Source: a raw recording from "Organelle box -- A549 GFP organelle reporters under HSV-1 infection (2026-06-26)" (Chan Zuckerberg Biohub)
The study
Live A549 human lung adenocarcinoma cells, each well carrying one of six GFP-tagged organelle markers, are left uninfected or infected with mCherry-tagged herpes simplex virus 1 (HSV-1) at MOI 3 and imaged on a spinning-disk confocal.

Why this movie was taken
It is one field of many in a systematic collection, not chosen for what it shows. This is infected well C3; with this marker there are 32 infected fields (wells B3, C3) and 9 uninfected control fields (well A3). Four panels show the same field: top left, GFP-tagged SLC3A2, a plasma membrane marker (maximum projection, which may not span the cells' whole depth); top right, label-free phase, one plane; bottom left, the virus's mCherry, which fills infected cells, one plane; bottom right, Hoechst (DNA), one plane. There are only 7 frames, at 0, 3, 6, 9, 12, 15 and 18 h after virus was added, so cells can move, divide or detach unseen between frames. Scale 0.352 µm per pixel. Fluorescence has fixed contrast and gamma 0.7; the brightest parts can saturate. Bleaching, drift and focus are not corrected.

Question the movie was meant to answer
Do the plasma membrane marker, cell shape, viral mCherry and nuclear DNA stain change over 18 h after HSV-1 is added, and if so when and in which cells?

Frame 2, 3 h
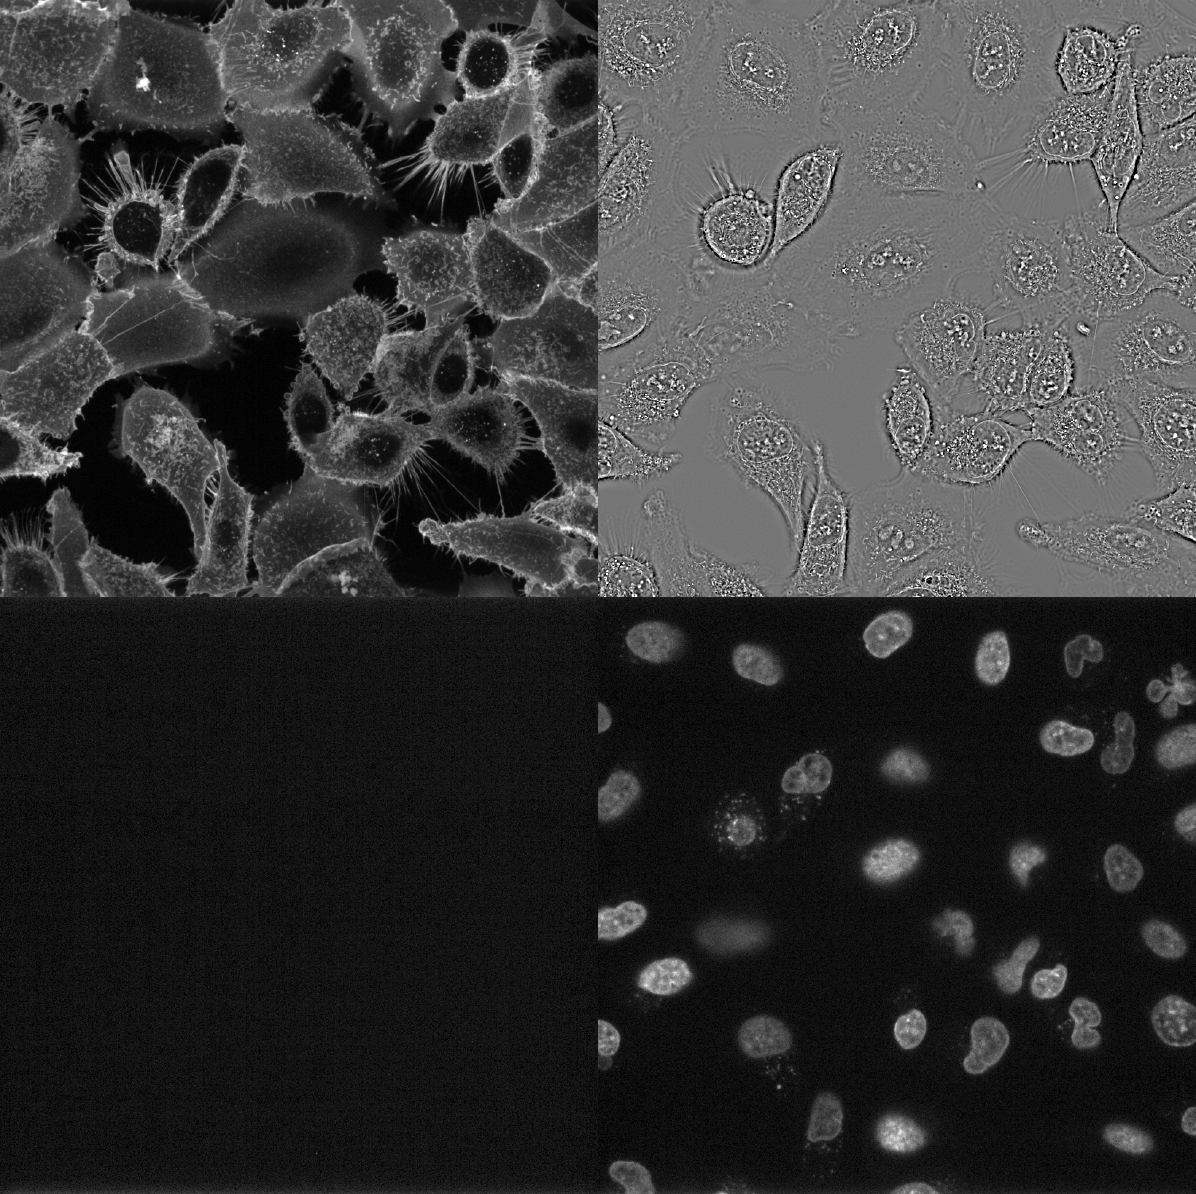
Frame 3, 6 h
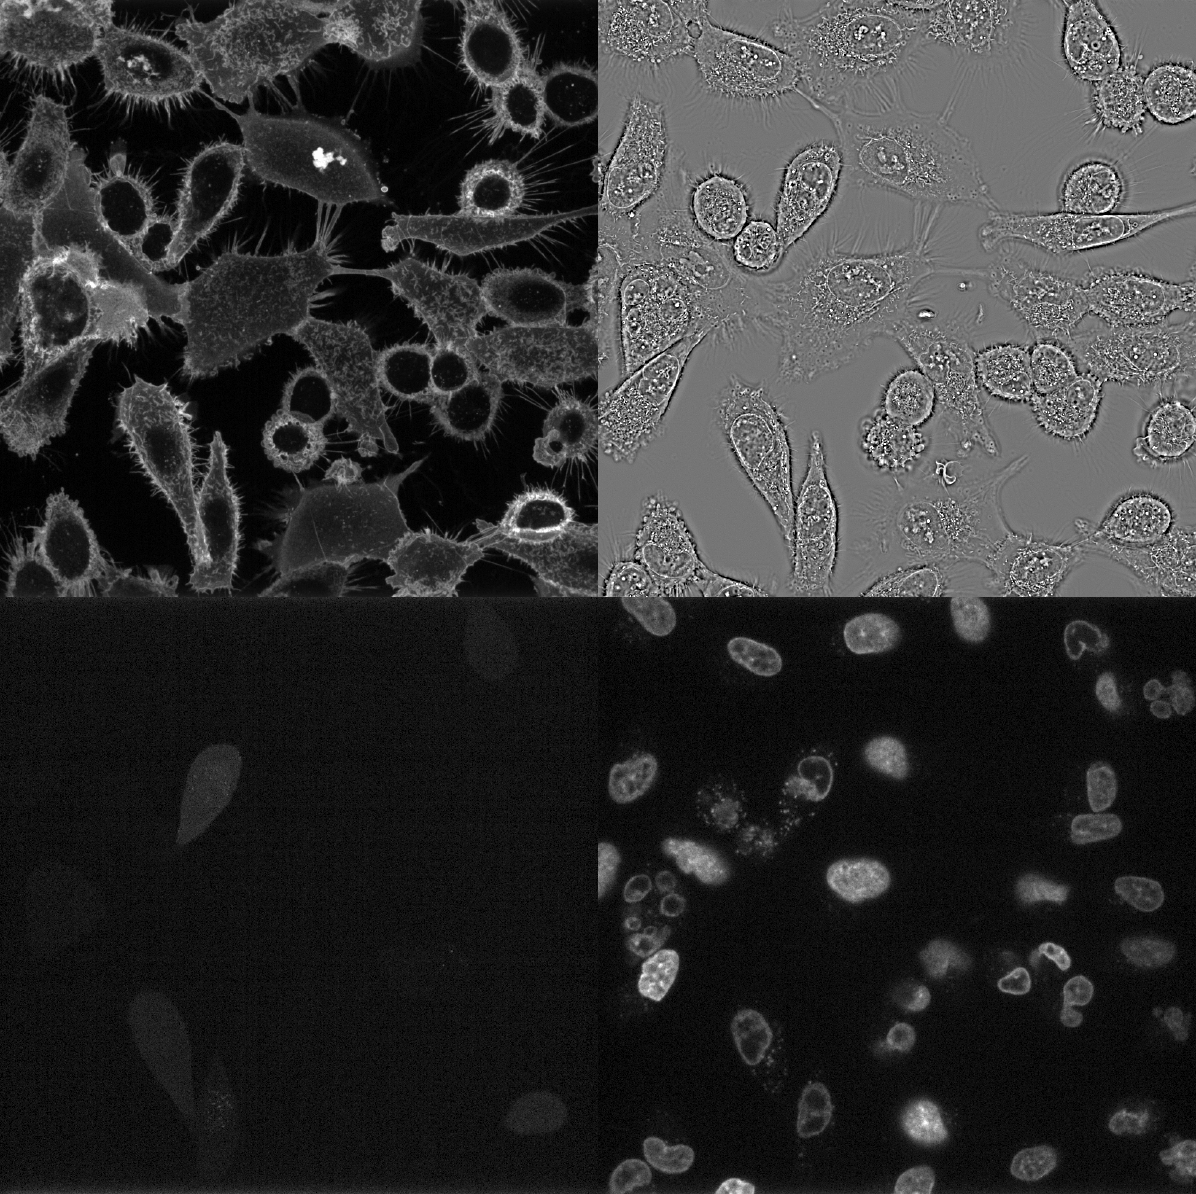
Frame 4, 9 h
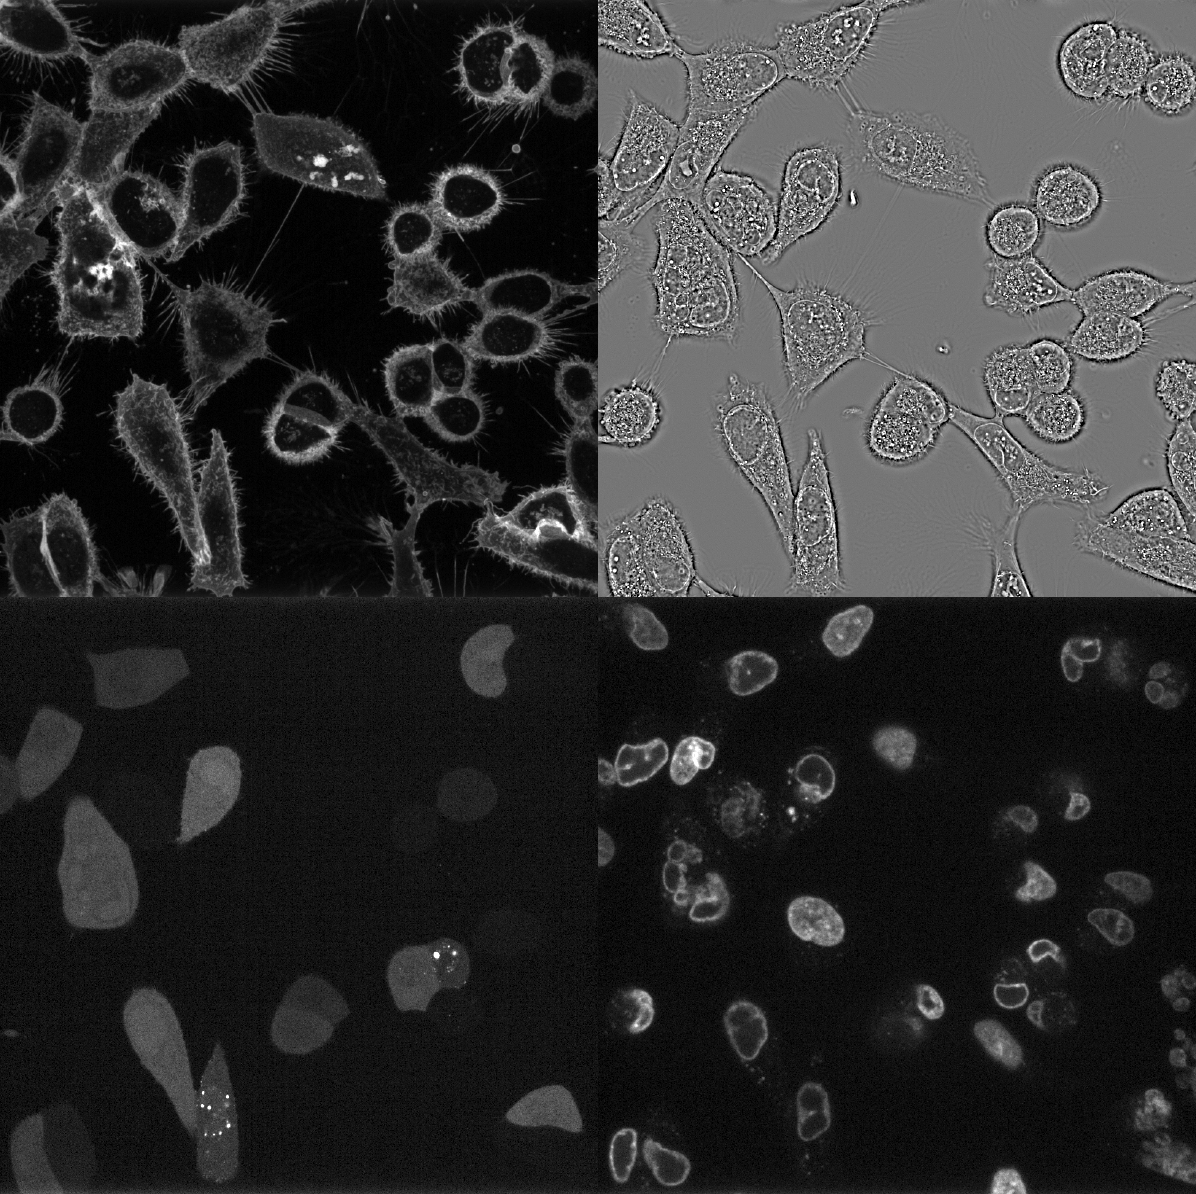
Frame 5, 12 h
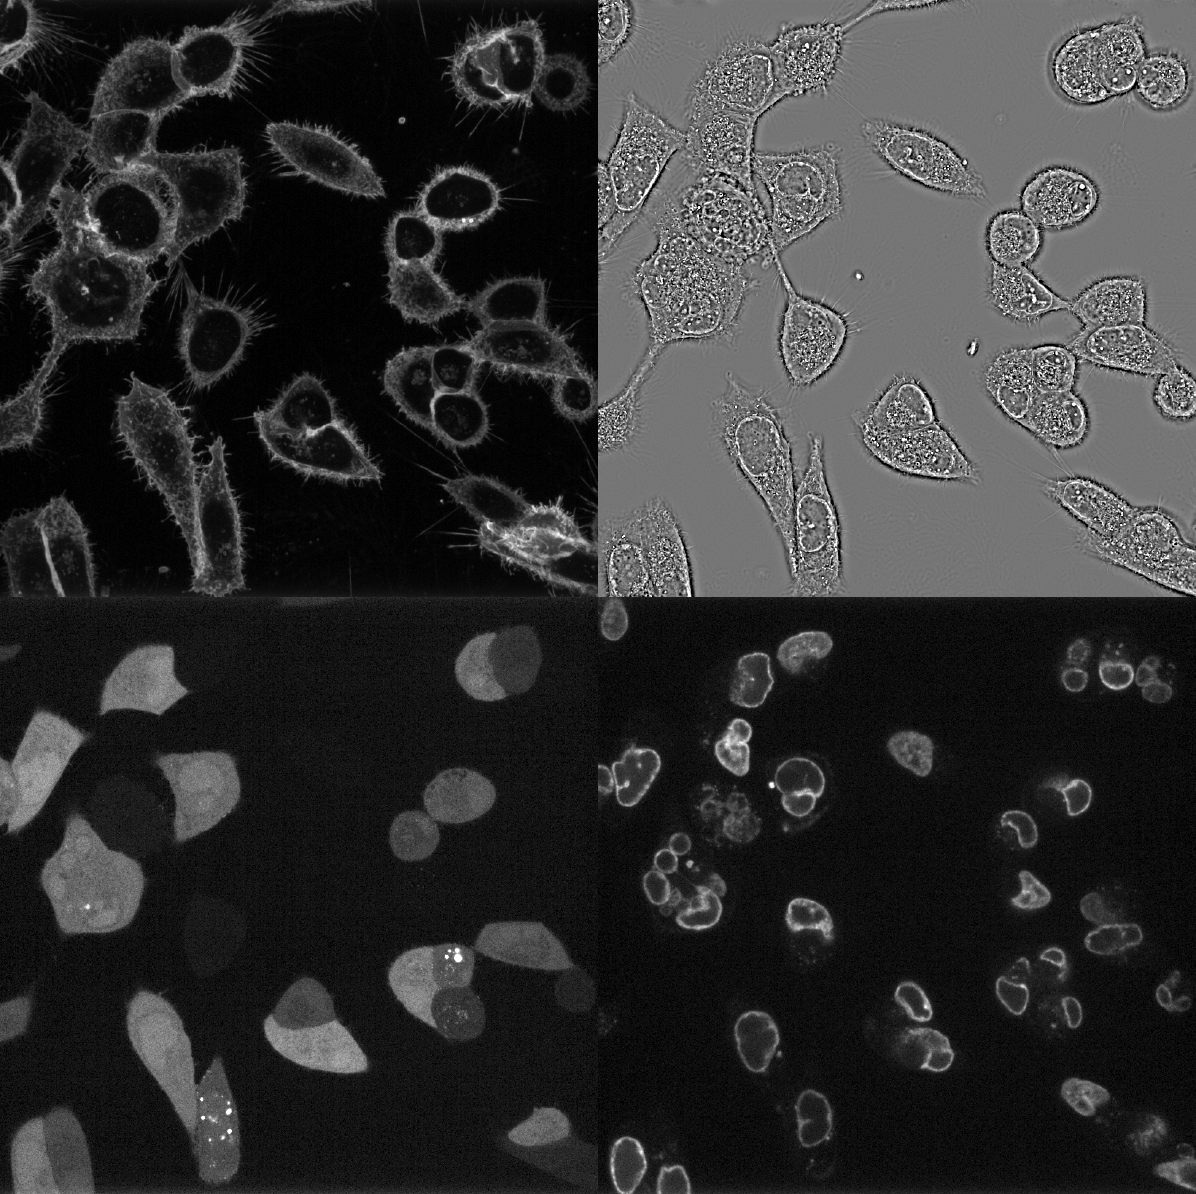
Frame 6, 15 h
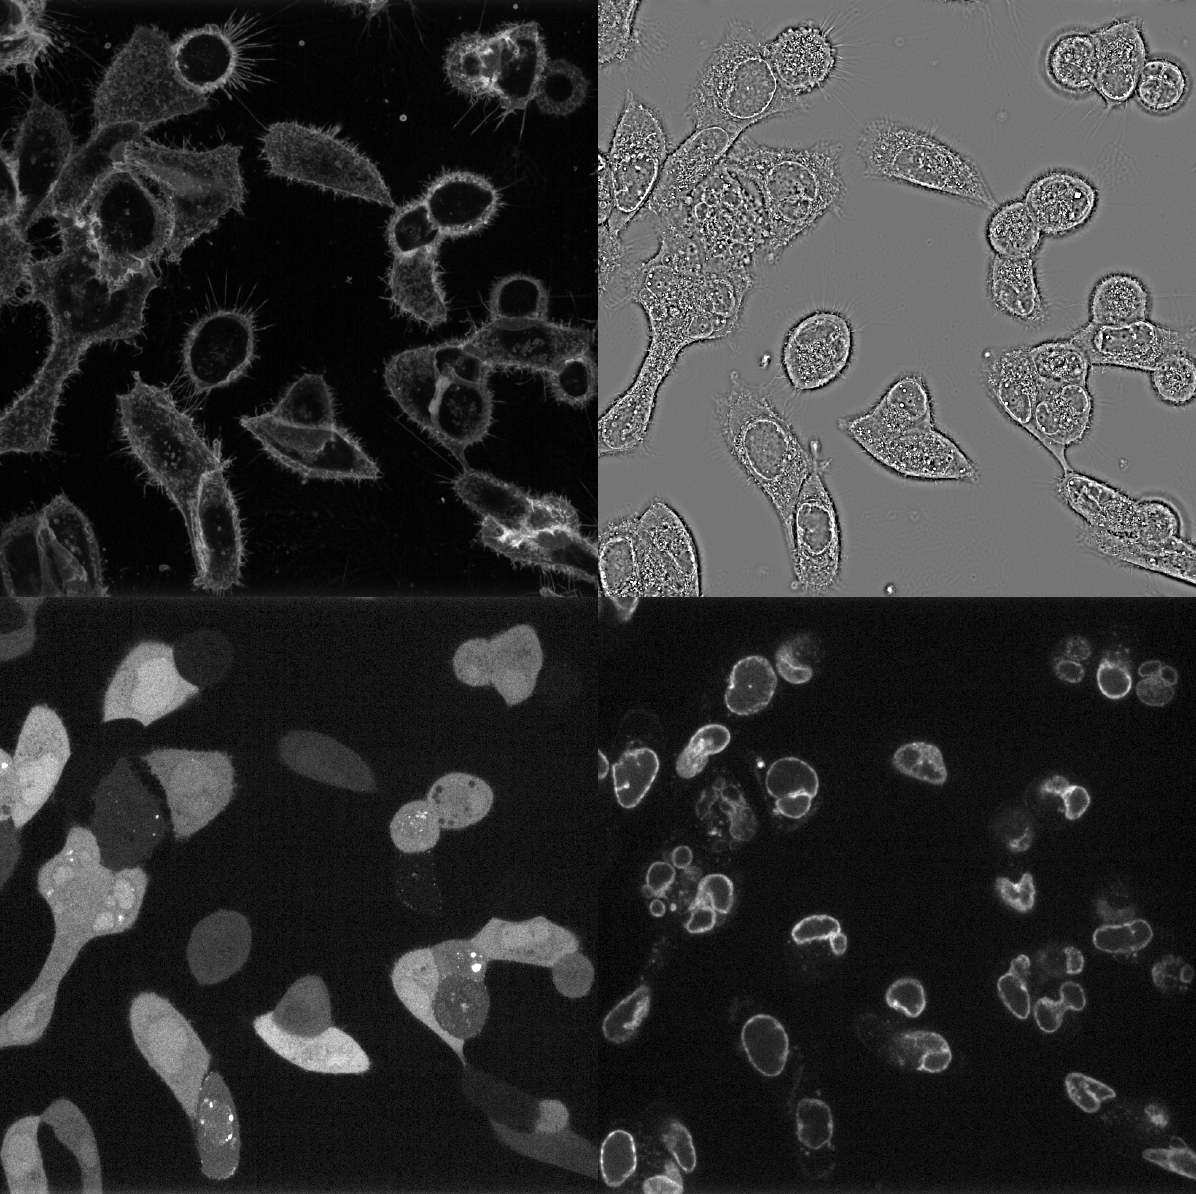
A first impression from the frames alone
The first cell to round up is among the last to express the reporter. Matched by position, the cell that forms a ball with long fibres at 3 h stays mCherry-dark at 6 and 9 h, is at most barely above background at 12 h, and is dim with bright dots at 15-18 h. The spindle beside it is the clearest expresser at 6 h. By 12 h the rounded cell seems to have re-spread into a broad cell with very granular phase texture, and cloud-like, speckled Hoechst stays at its position from 3 h onward, unlike the smooth rims of its neighbours. Inference: strong early contraction may mark a heavy entry response, stress or a restricted infection rather than fast viral expression. The Hoechst specks could be mitochondrial DNA, dye in vesicles or cytosolic DNA.

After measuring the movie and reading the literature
One early-rounding cell lights up late; no rule
One herpes-infected lung cell that balled up within 3 hours turned on the virus's red reporter late and slowly, but across four filmed fields cells that contract early do not light up later than the others, so this looks like one cell's history and not a rule.

Tests that came out weak or could not be run come first. A rule-based test of whether early-contracting cells express earlier gave 9 of 18 against 13 of 48 above threshold at 6 h (p = 0.089), so I do not claim they are earlier. Cause was not testable: no marker of mitosis, viral genomes or mitochondrial DNA was filmed. Four of 32 infected fields were opened.

The first reader saw a real cell, n = 1. Flat at 0 h, it is a ball with long fibres at 3 h, while the neighbour that contracted by the same frame becomes the field's clearest early expresser. The ball is slow: background-subtracted mCherry is 1.2 at 6 h and 5.7 at 9 h, against 31 and 84 in the neighbour, and still rising at 18 h. It is detectable at 9 h, and at 9 h it sits near the field's median, becoming clearly dim only from 12 h. The DNA-dye specks are already there at 0 h, and occur in uninfected multinucleate cells; the automatic speck count does rise in infected fields, but it is contaminated by nuclear edges and focus.

One event was missed. At 6 h the ball is two touching bodies; at 9 h one; by 18 h it holds several rimmed nuclear bodies. Failed division or lobing of an abnormal cell would explain this. Condensed chromosomes like those of a mitotic control cell are not seen at 3 h, but division could fall between frames.

The generalisation, early contraction meaning delayed or restricted expression, is not supported. Contracted cells still low at 9 h number 3 of 15, against 10 of 31 others. The continuous contraction score goes with more mCherry at 6 h (within-field r about 0.4, p <= 0.0035), but not significantly at 9 h, and not in field B3_3. My hand list (14 of 16 against 15 of 96) was stronger, but was picked with mCherry in view and is set aside.

In print, HSV-1 onset differs by over 3 h between cells (PMC5671993), rounding accompanies late-stage infection (PMC7948757), rounder HeLa cells carry more viral expression (PMC10374626), and division attenuates a reporter (PMC5676043). The record has no paper.

Seen: one early-rounding, slow-expressing cell, and no delay among early-contracting cells in four fields. Inferred: ordinary variability (about 60%), perhaps abnormal division (about 20%). Blinded scoring of all 32 fields, denser sampling and a mitosis marker would decide.

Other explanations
(a) Abnormal or failed division, with two bodies rejoining, slowing expression: about 20%. For: long fibres; two bodies at 6 h, one at 9 h; several nuclear bodies by 18 h; a control cell in A3_4 rounds with similar fibres in mitosis; division attenuates an HSV-1 reporter in print. Against: no condensed chromatin at 3 h (172 smoothed, inside the field's 101-189, against 255 in the control mitosis). Division could fall between frames, and the published effect concerned division after reporter onset.
(b) Restricted or heavy-entry infection or stress (the first reader): about 10%. For: slow rise, dim final level; two other contracted cells also late. Against: mCherry rises at every step to 18 h, nuclear rims appear, and contracted cells as a group are not late. No direct marker, so not excluded for this cell.
(c) Tracking swap: about 10%. For: 3 h gaps, two bodies at 6 h, crowding at 9-12 h. Against: specks and dim Hoechst stay at the position in every frame.
(d) Specks as DNA released by infection: unsupported as the origin, since present at 0 h and in controls. Against my reading: the automatic count rises in every infected field (main 46 to 333) and stays 4-48 in two controls. It includes nuclear-edge spots and depends on focus and cell height, so an infection-related increase is neither shown nor excluded. Mitochondrial nucleoids or dye in vesicles untested.

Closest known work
Nearest: PMC5676043 (passages opened): live single-cell HSV-1 reporter; lag 5 +/- 1.7 h; roundness was among the features, but cell cycle, velocity and local density carried most information on whether expression starts; 70% of dividing cells gained no reporter after division. Differs: features at the time of infection, division after onset, 12 h imaging, no account of a cell that balls up first and expresses late.
PMC7948757 (passages opened): HFF cells start to round at stage 3, when the late reporter appears, and are rounded at stage 4. Differs: snapshots; here contraction precedes visible mCherry.
PMC10374626 (passages opened): a smaller, rounder HeLa subpopulation had higher viral gene expression. Opposite to the focal cell.
PMC5671993 (passages opened): onset varies by more than 3 h between cells; substantial even at MOI 20.
PMC5595809, PMC6143240 (abstracts only): live mitochondrial nucleoids, a lead for the specks.
Left as new: only the anecdote of one cell.

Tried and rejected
Hand list of rounded cells (14 of 16 against 15 of 96): biased selection, replaced by a rule-based split (9 of 18 against 13 of 48), which is weaker. GFP darkness at the nucleus as rounding index: rho -0.16 with 6 h mCherry, not significant. Connected phase-texture areas merged neighbours and were unusable, so area loss itself was not measured. Within-frame phase-mCherry correlation at 6 h positive in two fields (0.51, 0.48), absent in two (-0.07, 0.17). Linking by position loses many cells (32-58 linked to 9 h). Phase score is a proxy: it also counts crowded neighbours within 40 px.

Data processing: mCherry and Hoechst are single planes, so thick round cells may read brighter and their nuclei smaller and dim; this could inflate an early trend but would not make the focal ball dim. Phase-mCherry correlation is near zero at 12 h (-0.04 to 0.14), which argues against a large thickness bias. GFP maximum projection could hide the relation of the two 6 h bodies. Gamma 0.7 changes sizes of differences, not ranks.

